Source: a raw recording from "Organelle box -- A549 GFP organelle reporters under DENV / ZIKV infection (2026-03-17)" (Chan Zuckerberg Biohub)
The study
Live A549 human lung adenocarcinoma cells, each well carrying one GFP-tagged organelle marker, were imaged in 3D every 6 h on a spinning-disk confocal in two uninfected wells, a Dengue-virus well and a Zika-virus well. The collection pairs organelle reporters with label-free phase across infection conditions; virus dose is not given.

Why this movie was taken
It is one field of uninfected control well A3, a comparison for the infected wells with the same marker. Left panel: GFP-tagged ACTB, a marker for the actin cytoskeleton, as a maximum projection that may not span the full cell depth, shown with gamma 0.7 and fixed contrast; the brightest parts can saturate. Right panel: label-free phase of the same field, one plane. Scale 0.353 µm per pixel. There are only 5 frames, at 0, 6, 12, 18 and 24 h after the first frame; filming began a few hours after virus was added to the infected wells. Cells can move, divide or detach unseen between frames. Bleaching, drift and focus are uncorrected. No channel reports infection, and fields of one well may overlap and are not independent replicates. The field was not chosen for what it shows and may be uneventful.

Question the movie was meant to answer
Without added virus, what do cell number, cell shape and the distribution and brightness of ACTB-GFP do over 24 h?

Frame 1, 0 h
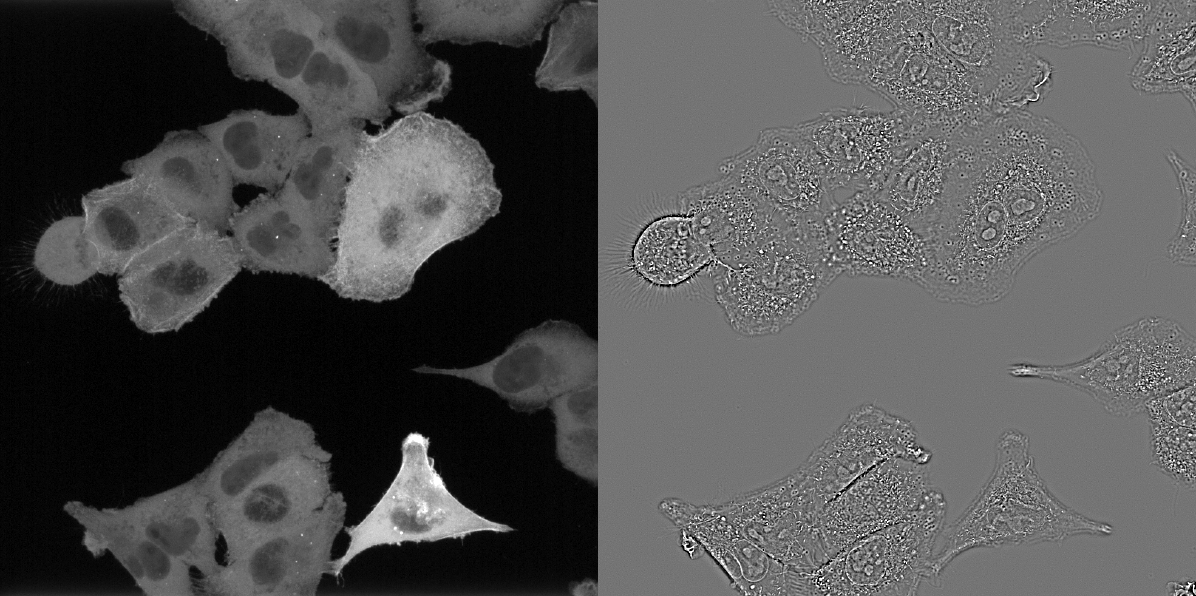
These A549 cells are lung-derived epithelial cancer cells that crawl, spread and divide on the substrate by remodelling actin. Monomers in the cytosol assemble into filaments that push out the leading edge, brace the cortex and anchor cell contacts, then disassemble back into the pool. ACTB-GFP reports both forms, so its even cytosolic haze probably includes much unassembled actin, while brighter rims and ruffles suggest filament-rich cortex. Without added virus, this field gives the baseline for growth, shape and actin distribution.

The culture is sparse, with cells joined in small islands and open substrate left to colonise. Most are flat and well spread, with nuclei standing out as ACTB-poor ovals and few obvious stress fibres. One large, brighter cell contains two nuclei and has a broad, fringed free margin, suggesting failed cytokinesis or fusion. Below it, a three-pointed cell carries the strongest signal, concentrated at one blunt tip and in clumps beside the nucleus; the tip is probably a protrusion, the clumps perhaps vesicle-associated actin or reporter aggregates. Such differences between neighbours probably reflect reporter level as well as actin organisation.

At one island's edge, a cell has rounded up for what is probably mitosis, refractile in phase and ringed by fine retraction fibres still reaching the substrate. It has lost its oval nucleus, and a single straight ACTB-poor bar crosses it instead, as chromosomes gathered on a metaphase plate would exclude actin. No chromatin marker confirms this, and a neighbour overlaps that side.

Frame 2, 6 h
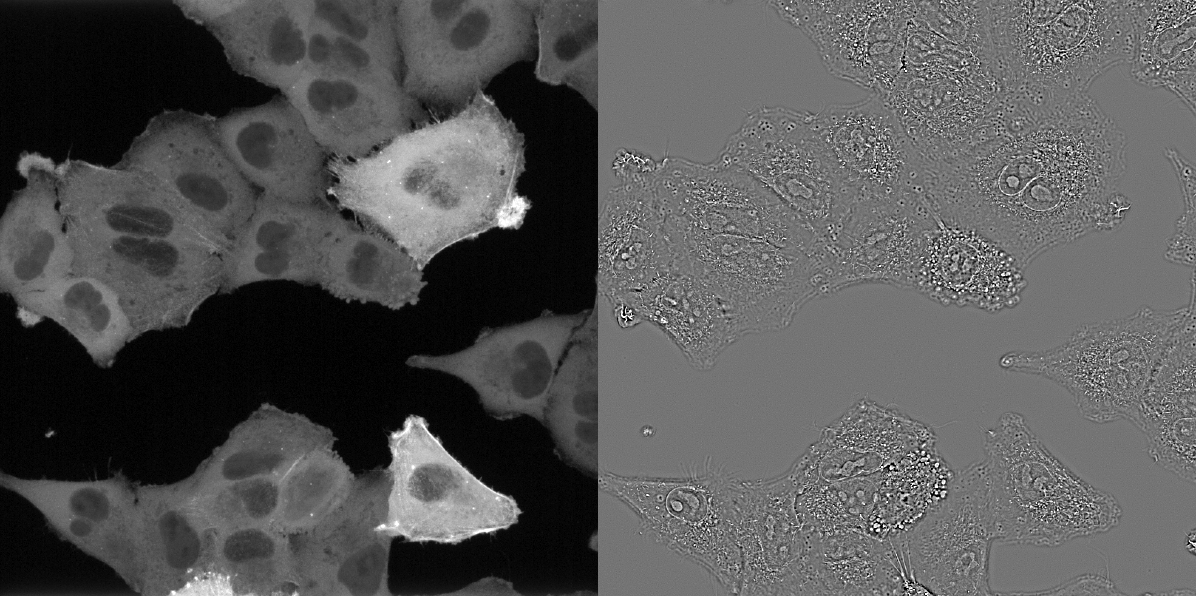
The cells keep remodelling actin as they crawl and spread, with no general collapse. The rounded cell is gone from its island edge, where two flat cells now sit with bright ruffles. The island has also gained about one nucleus, so the rounding was probably mitosis followed by respreading, although the six-hour gap hides the division itself and cells may have moved in.

The binucleate cell has exchanged its broad fringed margin for a more angular outline, an inward-curving edge and an ACTB-rich ruffle at one corner; its nuclei now lie close together. The three-pointed cell has widened, lost its perinuclear clumps and developed a bright cable along its free edge. Such edges probably reflect actomyosin tension between adhesive corners. The clumps' disappearance argues against stable aggregates and suggests transient actin structures.

Two cells, one in each island, have become granular and knobbly in phase. The upper one has small marginal blebs but an intact nucleus, so cortical contraction or early stress are both possible; death is not shown.

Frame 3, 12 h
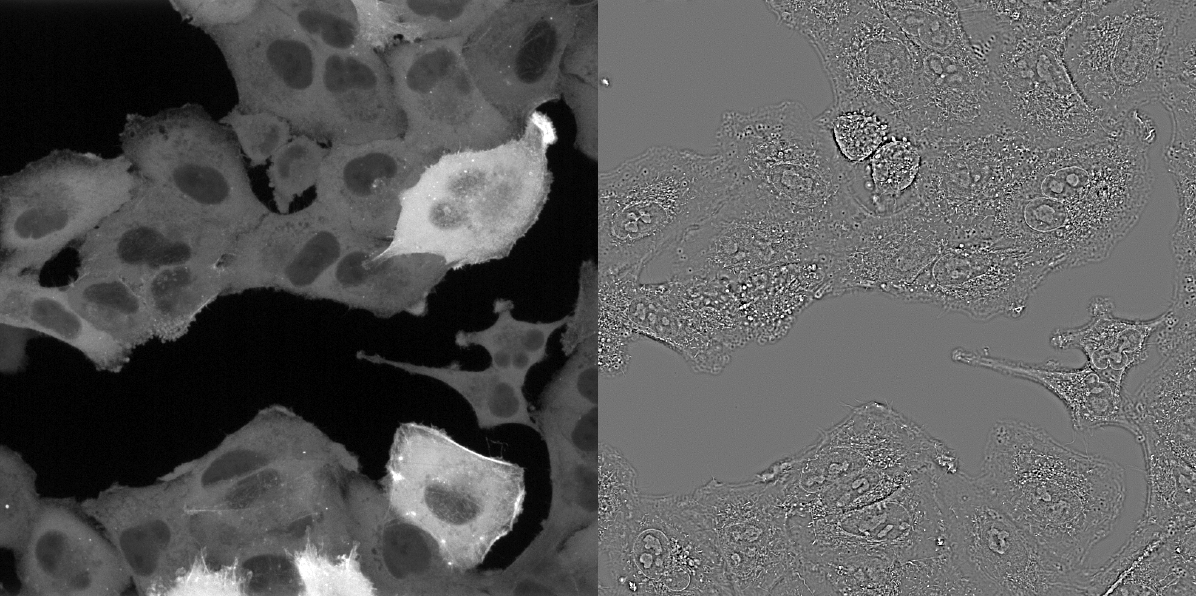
The islands keep reshaping as cells contract, respread and probably divide. The granular cell beside the binucleate one has flattened into a smooth-edged neighbour, and no granular cell remains in the lower island. This weakens the stress reading from 6 h: contraction was reversible, or these were cells respreading after division. In the upper island, two small, refractile, granular cells now sit side by side next to a new gap. They are probably daughters of a recent mitosis, though contraction of two neighbours would look similar. Another granular cell with a beaded margin lies at that island's free edge, so such contraction recurs at different sites.

The binucleate cell has re-polarised, moving its ACTB-rich ruffle to a new corner and drawing its opposite end into a thin tail, while the once three-pointed cell now holds a cable-edged, four-cornered shape. Nearby, the cell that already carried a tapered process at 0 and 6 h is replaced by two small, contracted cells in contact, perhaps its daughters. One bears a long, thin process whose tip reaches about 17 µm further than before. The other is branched, with three round ACTB-poor bodies, perhaps nuclear fragments from faulty mitosis or a lobed nucleus. Strongly labelled, spiky cells have spread further into view from below, so field brightness need not mean induction.

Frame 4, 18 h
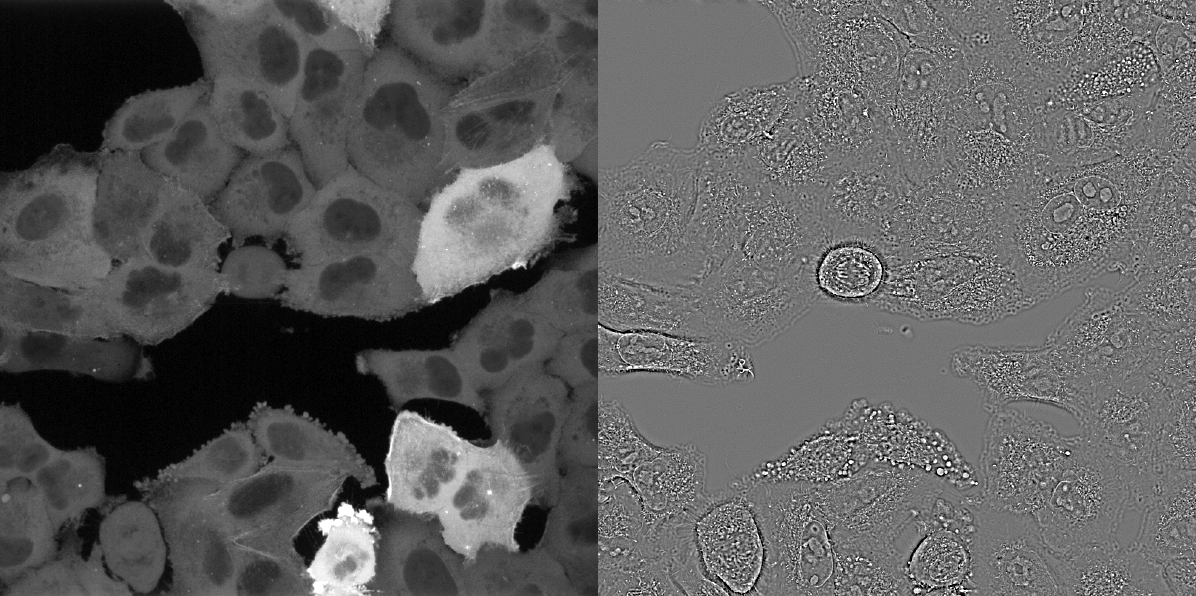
The islands keep filling space through division and spreading. Two cells are rounded up and probably in anaphase: one is refractile and tethered to neighbours at the upper island's edge, the other is a larger oval cell at the rim of the lower islands, pulled back from its neighbours on fine retraction fibres. Each lacks an oval nucleus and contains two parallel ACTB-poor bands, about 8 and 11 µm apart, as expected of separating chromosome sets.

The two granular cells from 12 h are gone; flat, nucleated cells occupy their place and the adjoining gap has closed, supporting respreading daughters over lasting damage. A similar granular pair now crowns the lower island, margins beaded with blebs, as in cells respreading after mitosis, although stress could look alike.

The four-cornered cell's area now holds two lobed nuclear groups instead of one nucleus, with notches in the outline between them. This suggests a recent division, but no boundary is resolved, so two touching daughters and one binucleate cell both remain possible; its edge cable persists. The binucleate cell has withdrawn its tail and corner ruffle. The long process kept its tip in place while the cell body broadened towards it, so it guided spreading. Its three-bodied neighbour has flattened, making imminent death less likely. Below, a strongly labelled cell is compact and blebbing; concentrated reporter there need not mean more ACTB.

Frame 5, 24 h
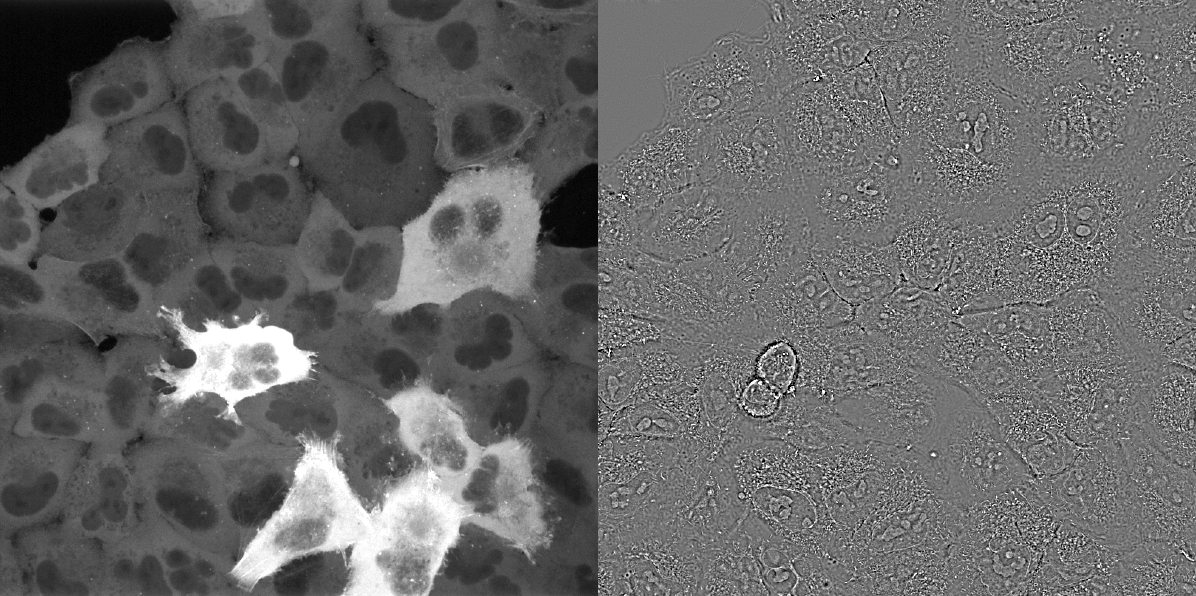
The islands have merged into a nearly continuous sheet covering about 95% of the field, against 78% at 18 h. Visible nuclei also rose, from roughly 46 to 60, so added cells, through division or entry, account for the filling more than extra spreading does. Open substrate survives only in small areas at the sheet's margins. Most free margins have become cell contacts, and the beaded blebs are gone, fitting respreading rather than lasting damage. Both large round cells have also disappeared; beside the upper one's place lie paired nuclei that could be its daughters, as expected if it completed anaphase.

Two moderately bright neighbours, each with a lobed nucleus, now occupy the four-cornered cell's area, the outline between them more deeply notched, favouring completed division if they derive from it. Strongly labelled cells have spread or moved in, one spiky and multilobed, another anchoring a corner with parallel ACTB-rich bundles, probably contractile fibres. Their origins are uncertain, and the compact blebbing cell may be among them, so local brightness need not mean induction. Beside the spiky cell, a refractile pair overlies ACTB-poor spots, perhaps rounded daughters or dying cells.

Over 24 h, this uninfected field filled without general actin collapse.

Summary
A549 cells colonise open substrate by dividing, assembling actin at spreading margins, contracting their cortex and joining neighbours. ACTB-GFP reports filaments and unassembled actin together, so most cells show a cytosolic haze with brighter ruffles, rims or cables. At 0 h, small islands were separated by bare substrate, and one edge cell was rounded on retraction fibres with a metaphase-like ACTB-poor bar. By 6 h it had gone and flat, nucleated cells occupied its area, fitting mitosis and respreading. Granular cells at 6 h and a refractile pair at 12 h were each followed by flat cells, so contraction was probably transient. By 18 h the islands had broadened, with two rounded cells holding paired, anaphase-like bands and a beaded, blebbing pair. By 24 h they formed a nearly continuous sheet. The binucleate cell apparently kept its high ACTB-GFP level while repeatedly reshaping its margin. Other strongly labelled cells became prominent, partly through entry from below. Three probable divisions were caught in progress, but none could be followed to completion.

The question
The movie answers it partly. Without added virus, visible nuclei rose from about 22 to about 60 between 0 and 24 h (counted by eye; lobed nuclei make this approximate), but division and immigration cannot be separated. Cell cover rose from 43% to 95% of the field, so the area per nucleus did not increase and the gap filled mainly with more cells. Cells changed from spread island members with many free margins to neighbours in a near-continuous sheet; rounding, granularity or blebbing at 0, 6, 12 and 18 h was followed by spread cells. ACTB-GFP stayed a diffuse haze in most cells, while edge ruffles and cables shifted or disappeared as free margins closed. Mean field brightness about doubled, in step with cover, while the typical level within cell-covered area fell by about 14%. A few very bright cells, some saturated, contributed more at 24 h. This does not show increased actin expression; bleaching is uncorrected. Cover also rose, from 40–51% to about 85%, in three other uninfected fields. One field cannot represent the well.

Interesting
1. Binucleate and lobed nuclei are common. The bright binucleate cell apparently persists from 0 to 24 h without visible division, suggesting a failed cytokinesis or fusion that left it slow to cycle or arrested. Persistence is fairly certain, cause unknown. Test with a chromatin marker, a cell-cycle reporter and imaging every few minutes.

2. ACTB-GFP level differs strongly between neighbours. Two moderately bright cells at 24 h occupy the four-cornered cell's area, which could mean that reporter level is inherited. Confidence is low because the lineage is unresolved. Track lineages and compare GFP with total actin and phalloidin staining.

3. ACTB-rich edge cables between corners, absent or faint at 0 h, persist in the four-cornered cell from 6 to 18 h and are not evident in its area at 24 h, after gaps close. In MDCK colonies, actin cables assemble at concave free edges and pull like purse strings (PMC10482382). Free edges here may likewise carry tension that contacts redistribute. Confidence is moderate for the cables, low for tension. Test with myosin-II imaging, laser cutting and myosin inhibition.

